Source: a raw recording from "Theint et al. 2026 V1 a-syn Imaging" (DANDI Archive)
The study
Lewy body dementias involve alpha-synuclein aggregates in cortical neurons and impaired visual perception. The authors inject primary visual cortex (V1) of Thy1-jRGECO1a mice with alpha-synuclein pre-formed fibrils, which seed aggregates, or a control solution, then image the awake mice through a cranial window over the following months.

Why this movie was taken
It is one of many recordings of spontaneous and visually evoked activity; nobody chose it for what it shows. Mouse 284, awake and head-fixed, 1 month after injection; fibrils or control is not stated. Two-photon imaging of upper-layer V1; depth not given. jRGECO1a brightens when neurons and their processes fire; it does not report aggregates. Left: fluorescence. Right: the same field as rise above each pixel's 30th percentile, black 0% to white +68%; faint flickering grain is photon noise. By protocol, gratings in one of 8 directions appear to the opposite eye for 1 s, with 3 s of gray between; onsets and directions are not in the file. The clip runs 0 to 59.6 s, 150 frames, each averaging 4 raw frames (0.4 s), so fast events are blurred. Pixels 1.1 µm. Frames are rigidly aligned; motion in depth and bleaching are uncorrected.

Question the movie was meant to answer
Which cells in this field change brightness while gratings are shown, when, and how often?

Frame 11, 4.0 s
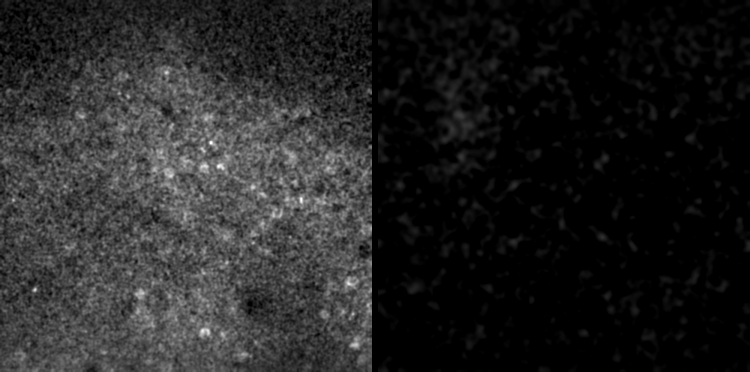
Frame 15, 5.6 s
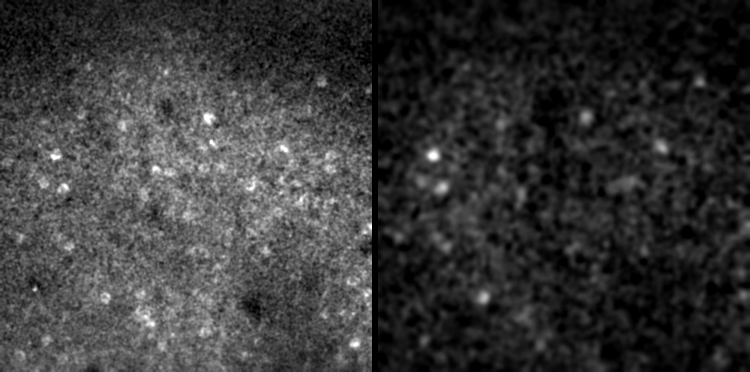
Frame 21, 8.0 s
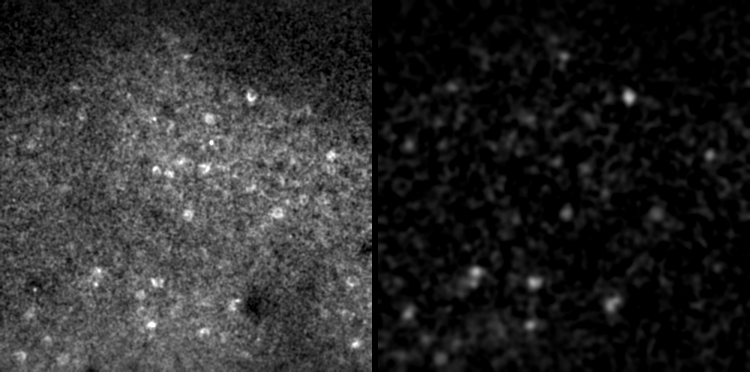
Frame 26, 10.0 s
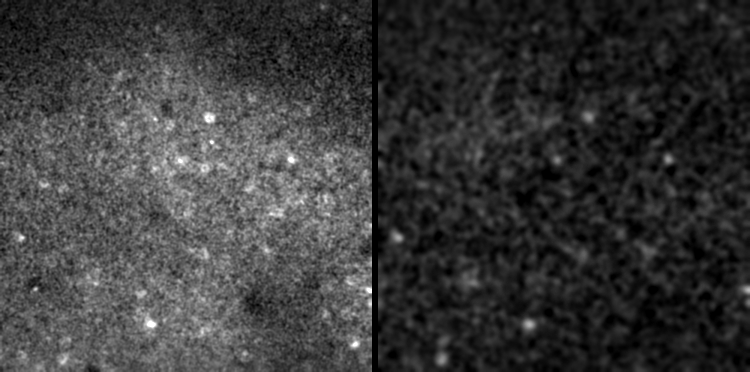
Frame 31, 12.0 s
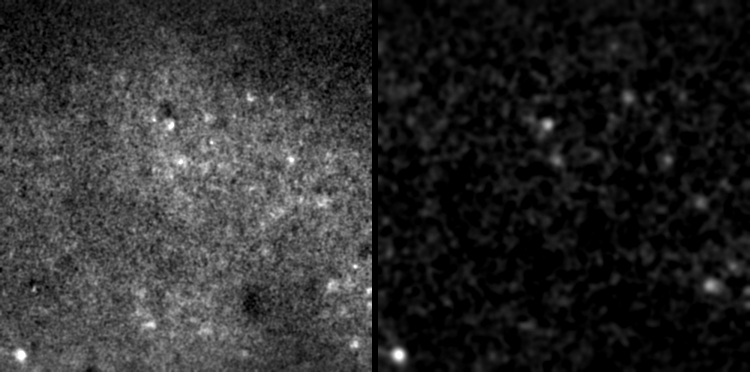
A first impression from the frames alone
One neuron answers almost every 4 s cycle while its immediate neighbour rarely does. Seen: this soma brightens for about 1.2 s in 14 of 15 successive cycles from 2.4 s (for example 10.4, 14.4, 27.2, 30.4, 46.8, 50.8 s). The adjacent cell is strong in only a few (22.4, 26.8, 38.8 s). Established: most upper-layer mouse V1 pyramidal cells are direction or orientation selective and vary from trial to trial. Inference: if the gratings change direction between trials, a response to nearly all of them means broad tuning, or a cell driven by contrast onset or luminance. Because the neighbour differs, shared focus change or neuropil contamination is an unlikely cause. Broad tuning could be normal for this cell or an early loss of selectivity; treatment is unknown.

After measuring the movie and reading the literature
One neuron answers every stimulus cycle, its neighbour few
In an awake mouse, one visual-cortex neuron brightened in 15 of 15 four-second stimulus cycles, probably covering all eight directions of moving stripes, while a cell about 20 µm away brightened in only 3 to 6; this looks like ordinary broad responsiveness, and the movie cannot say whether disease is involved.

A soma at the lower right of this V1 field brightens in 15 of 15 stimulus cycles, strongly in 14 (mean rise 34%), and in 0-1 of 15 when shifted by half a cycle. The count stays at 14-15 for five ways of measuring it, including without neuropil subtraction. Its neighbour about 22 µm away responds in 3-6 of 15, or 5-8 at a lenient threshold. A nearby vessel changes 1.3% per cycle and residual motion is uncorrelated. Averaging four raw frames blurs onset timing, the one-minute excerpt limits repeats to two per step, and display clipping lowers the peaks; none of these would create a lock in one cell. Clipping is heavier in the neighbour's brightest frame (82% of pixels), so its few peaks are underestimated, but not their number.

Several tests cannot be run: there is no stimulus log, treatment label, aggregate image or behaviour record, and the cell's field matches neither of the other two movies of this mouse. What can be asked is whether the stimulus changed. In the other cells, with this one left out, response patterns repeat at a lag of eight trials: 7 of 7 pairs, p = 0.0017 corrected. The repeat is significant in 3 of 4 grating movies and 0 of 2 black-screen movies. I infer a fixed eight-step order, hence all eight directions within the clip. The cell answers 8 of 8 steps, the weakest at 39% of the strongest.

Some measurements went against me. The neighbour's apparent selectivity is no greater than in shuffled trials, so I can say it responds weakly and intermittently, not that it is tuned. The answering cell's own step preferences do not repeat significantly (p = 0.07), so drive by contrast or onset fits as well as broad tuning. It also has off-cycle activity at 12-17.6 s. Against arousal, its trial size does not follow the whole field (r = -0.05).

Similar but weaker examples exist: 1-2 locked regions in each of 4 grating movies from 3 mice, against 0 of 340 regions in 2 black-screen movies and none at seven wrong periods. The treatment of all these mice is unknown. The nearest paper I opened uses the same mouse line and grating directions and reports a range of orientation selectivity, mostly in projection neurons (PMC6181368). The source paper could not be opened.

Seen: one cell that answers every cycle beside one that seldom does. Inferred: all eight directions were shown. Untested: cell type, cause, and any link to alpha-synuclein. This is an ordinary finding.

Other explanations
1. Contrast, luminance or onset drive rather than grating motion. For: near-equal drive at every step, and no significant step preference (p = 0.07). Against: nothing decisive; 0.4 s frames cannot separate it. A variant of the main reading, perhaps 40% within it.
2. One direction only in this clip. Against: lag-8 repeat in the other cells, 7 of 7 pairs. The repeat shows an 8-step order, not that each step is a different direction. Under 3%.
3. Focus, motion, light leak or neuropil. For: vessel r = 0.23 with L. Against: that vessel changes 1.3% against L's 34%, and the count holds with and without ring subtraction. Under 3%.
4. Interneuron. For: less selective on average (PMC9329297). Against: Thy1 drives mostly projection neurons (PMC6181368). About 7%.
5. Stimulus-linked arousal or running. For: field-wide 0.25 Hz component. Against: L's trial size does not follow the field's (r = -0.05). No behaviour record, so untested directly. About 5%.
6. Loss of selectivity caused by alpha-synuclein. Untestable here. About 4%.

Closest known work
Nearest opened: PMC6181368 (passages). Same indicator line, V1 and gratings in 8 directions; it reports OSI distributions and mostly projection-neuron labelling. Differs: no fibrils; no adjacent-pair example in the passages read.
PMC7092962 (passages): about half of mouse V1 cells respond to gratings, and selectivity falls with depth. Differs: OGB-1 dye, no synuclein.
PMC9329297 (passages): adult excitatory OSI averages 0.57 and inhibitory 0.36. Differs: no synuclein; OSI may be defined differently.
PMC8643497 (passages): cortical dysfunction after alpha-synuclein seeding; no visual tuning in the passages found.
PMC3327881: not available, title seen in reference lists only.
Left as new: nothing biological beyond one more example.

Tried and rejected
My earlier claim that R is 'more selective' was tested against shuffled trials and dropped. So was the use of L's r = 0.59-0.61 step repeat as evidence of real step preference (p = 0.07). A first lag-8 test, with phase chosen by population mean, gave p = 0.23 in the main movie, 0.0008 in other6, and 0.73 and 0.77 in the other two grating movies; the mean phase missed the main movie's response window, so all 10 phases were tested with permutation correction. That choice came after seeing a check, and in the other movies the best lag-8 phase was not independently shown to be the stimulus phase. Field matching to the other mouse 284 movies failed, while the two others matched each other at (11, -24).

